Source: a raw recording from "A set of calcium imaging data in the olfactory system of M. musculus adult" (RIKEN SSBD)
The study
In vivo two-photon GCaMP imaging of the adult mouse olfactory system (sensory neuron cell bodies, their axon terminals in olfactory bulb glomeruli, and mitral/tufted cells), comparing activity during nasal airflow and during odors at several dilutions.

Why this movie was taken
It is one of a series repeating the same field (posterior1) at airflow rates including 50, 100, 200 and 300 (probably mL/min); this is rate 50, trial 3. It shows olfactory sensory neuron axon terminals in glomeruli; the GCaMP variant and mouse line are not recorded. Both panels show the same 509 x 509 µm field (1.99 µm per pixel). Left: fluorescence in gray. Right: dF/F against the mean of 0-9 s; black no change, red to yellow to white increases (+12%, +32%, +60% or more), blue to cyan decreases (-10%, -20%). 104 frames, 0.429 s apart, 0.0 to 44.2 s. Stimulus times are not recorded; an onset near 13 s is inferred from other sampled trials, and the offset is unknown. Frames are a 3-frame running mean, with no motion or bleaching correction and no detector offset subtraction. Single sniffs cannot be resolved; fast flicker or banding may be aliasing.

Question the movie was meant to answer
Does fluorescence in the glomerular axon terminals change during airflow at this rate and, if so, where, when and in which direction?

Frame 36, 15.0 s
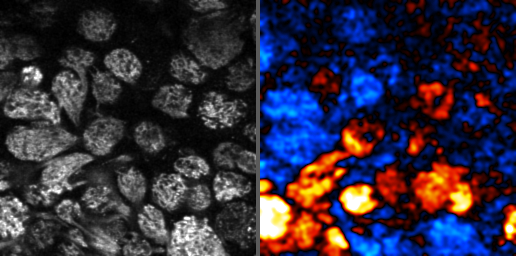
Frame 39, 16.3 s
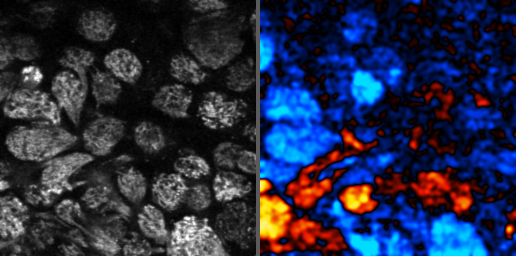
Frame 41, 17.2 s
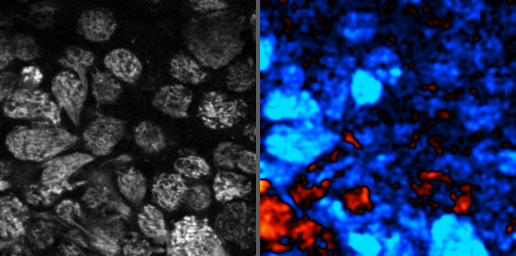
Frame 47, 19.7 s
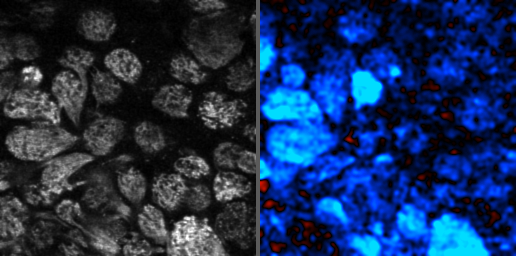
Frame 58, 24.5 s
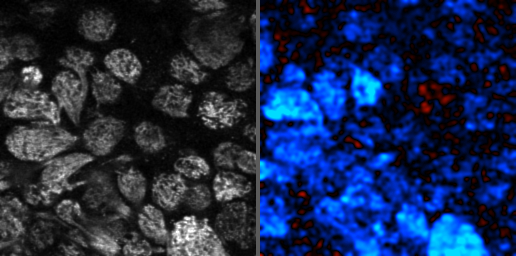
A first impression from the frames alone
Airflow-locked loss of terminal calcium with sharp glomerular borders, lasting beyond the excitation. Seen: the small glomerulus stands below its neighbours at 15.0 s, several others pass 20% below reference by 16.3-17.2 s, and recovery starts mostly after about 22 s. Quiet glomeruli between them lose far less. From the notes: the main decreases repeat in other trials. Inference: airflow may lower tonic sensory firing, perhaps by removing ambient odor from the nose, which is a source not considered in the notes; direct receptor inhibition, lateral presynaptic inhibition, or altered breathing are alternatives.

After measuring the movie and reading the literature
Nasal airflow repeatedly dims particular smell-input glomeruli
When air starts to flow through the mouse's nose, the same minority of smell-input clusters in one imaged field loses calcium signal in every one of six recordings, by about a quarter in the clearest cluster; the cause is untested.

Cause is untested: nothing here images somata, follows breathing, filters the air, blocks inhibition or uses a reference dye.

Each glomerulus collects axons of sensory neurons sharing one receptor. They fire at rest, so terminal calcium can fall as well as rise. It does: of 46 blindly segmented regions, 12 lose more than 5% in 4 of 4 trials at flow 50; all 12 also at 100 and 9 at 300, against 0-1 per movie before onset. The clearest, the small glomerulus, loses 24-28% at 50, 28% at 100 and 21% at 300.

Could processing make this? The three-frame mean blurs timing but cannot create glomerulus-shaped losses. Dips survive without correction and with any reference glomerulus left out, drift is tiny, and texture is preserved in the four regions tested. The separately computed dF/F panel agrees for the small glomerulus. This trial's cyan is exaggerated by a field-wide run-down beginning before onset.

Timing needs rewording. At 50 the strongest excited glomerulus reaches baseline by 20 s, when all six measured regions remain 8-27% low. In the 100 and 300 trials that excited glomerulus falls off at 24.0 s, and the small glomerulus starts recovering at 24.0-26.2 s in all six movies. Its suppression probably spans the flow; there is no stimulus log.

Do excited neighbours cause it? For the small glomerulus this fits poorly: excitation grows from about 12% to 158% while its dip does not deepen. But 5 of 6 regions deepen at 300, and three recover at 18-22 s at 50 yet 25-27.5 s at 300, as excitation would predict. An apparent axon bundle dims too, but its identity is by eye and a larger automatic segment barely falls at 300. I therefore put reduced sensory firing at about 55% and presynaptic inhibition at 30%. Ambient-odor removal alone is about 15%: only 1 of 6 regions fails to deepen as it might predict, and clean air did not significantly shift basal maps as a group in awake mice (PMC13116878).

The nearest opened paper, PMC6768483, reports odor-free flow and pressure effects of both signs on sensory glomeruli, including mild dorsal suppression, as regional averages. What remains is suppression of individual glomeruli, repeated in one field. The probable source, Iwata 2017, could not be read and its Figure 1D likely plots these recordings, so I call this a new case of a known kind.

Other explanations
1. Presynaptic inhibition driven by excited glomeruli, about 30%. For: 5 of 6 measured regions are deeper at 300, and edge, horizontal teardrop and fibrous region start recovery at 18-22 s at 50 but 25-27.5 s at 300, as excitation does. Against: small glomerulus not deeper (-26 mean at 50, -28 at 100, -21 at 300) while the excited plateau is about 12, 53, 158%; it holds full depth to 24 s at 50 after excitation has gone. PMC7335155 cites evidence that such inhibition is largely intraglomerular. Excited glomeruli outside the field are not excluded.

2. Altered breathing or nasal sampling, about 10%; no trace. It would itself act through firing, and overlaps the main explanation.

3. Post-excitation undershoot, under 5% for the main dips, which start without a rise; likely for (150,223), which rises first, and possible for the upright teardrop.

4. Motion, focus, bleaching, display, under 3%. Run-down is real in this trial but field-wide and pre-onset.

5. Blood absorption or pH, about 3%: would have to follow single glomerular borders; not formally excluded without a reference dye.

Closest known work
PMC6768483 (opened, passages read), nearest: OSN glomeruli with clean air and vacuum. Same: odor-free flow or pressure changes OSN input in both directions; lateral bulb negative to positive pressure change, dorsal bulb 'mild response suppression'. Differs: regional z-scored averages. Left as new, subject to the unread source: repeatable suppression of individual identified glomeruli beside excited ones, with its time course.

PMC13116878 (opened): basal glomerular map sustained by endogenous and airflow-driven OSN spiking; clean air no significant group effect, some glomeruli slightly up or down. Differs: slow ratio maps, awake, no airflow-locked dips in passages read.

PMC7335155 (opened): OSN terminals and somata; inhibitory odor responses easier to see in glomeruli than somata. Differs: odor.

PMC3578271 (opened): odor-induced decrease in a glomerulus (mixed pre/postsynaptic dye) and in tonically active juxtaglomerular cells. Differs: odor, cell type.

PMC6597857 (opened): clean-air inhalation suppresses some tufted and mitral cells. Differs: output cells.

Not readable: Iwata 2017; Inagaki 2020 (OSN inhibition by odors; title only); Connelly 2015.

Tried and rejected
Chance: rejected (0-1 of 46 segments in the null; 108 hand-ROI pseudo-dips). Choice of reference glomeruli: dips survive uncorrected and leave-one-out. Gray-panel processing: the separately computed right panel also shows strong decrease in the small glomerulus in 6 of 6 movies. Run-down as whole explanation: rejected, but it inflates this trial. Excluding excited pixels: 50-trial map correlation stays 0.76-0.84.

Went against my reading: 5 of 6 regions deepen at 300; three recover early at 50 and late at 300; the automatic bundle segment falls only 4% at 300; map agreement with 300 is only 0.49-0.76. Median-referenced counts of segments deepening at 300 (8 of 12) are inflated, because the field median itself rises 10.6% there. The small bright glomerulus (31,75) is inconsistent and not counted.

Cannot be run here: somata, breathing, reference dye, GABA-B block, filtered air, no-flow control. Checks were papers not in the collection.

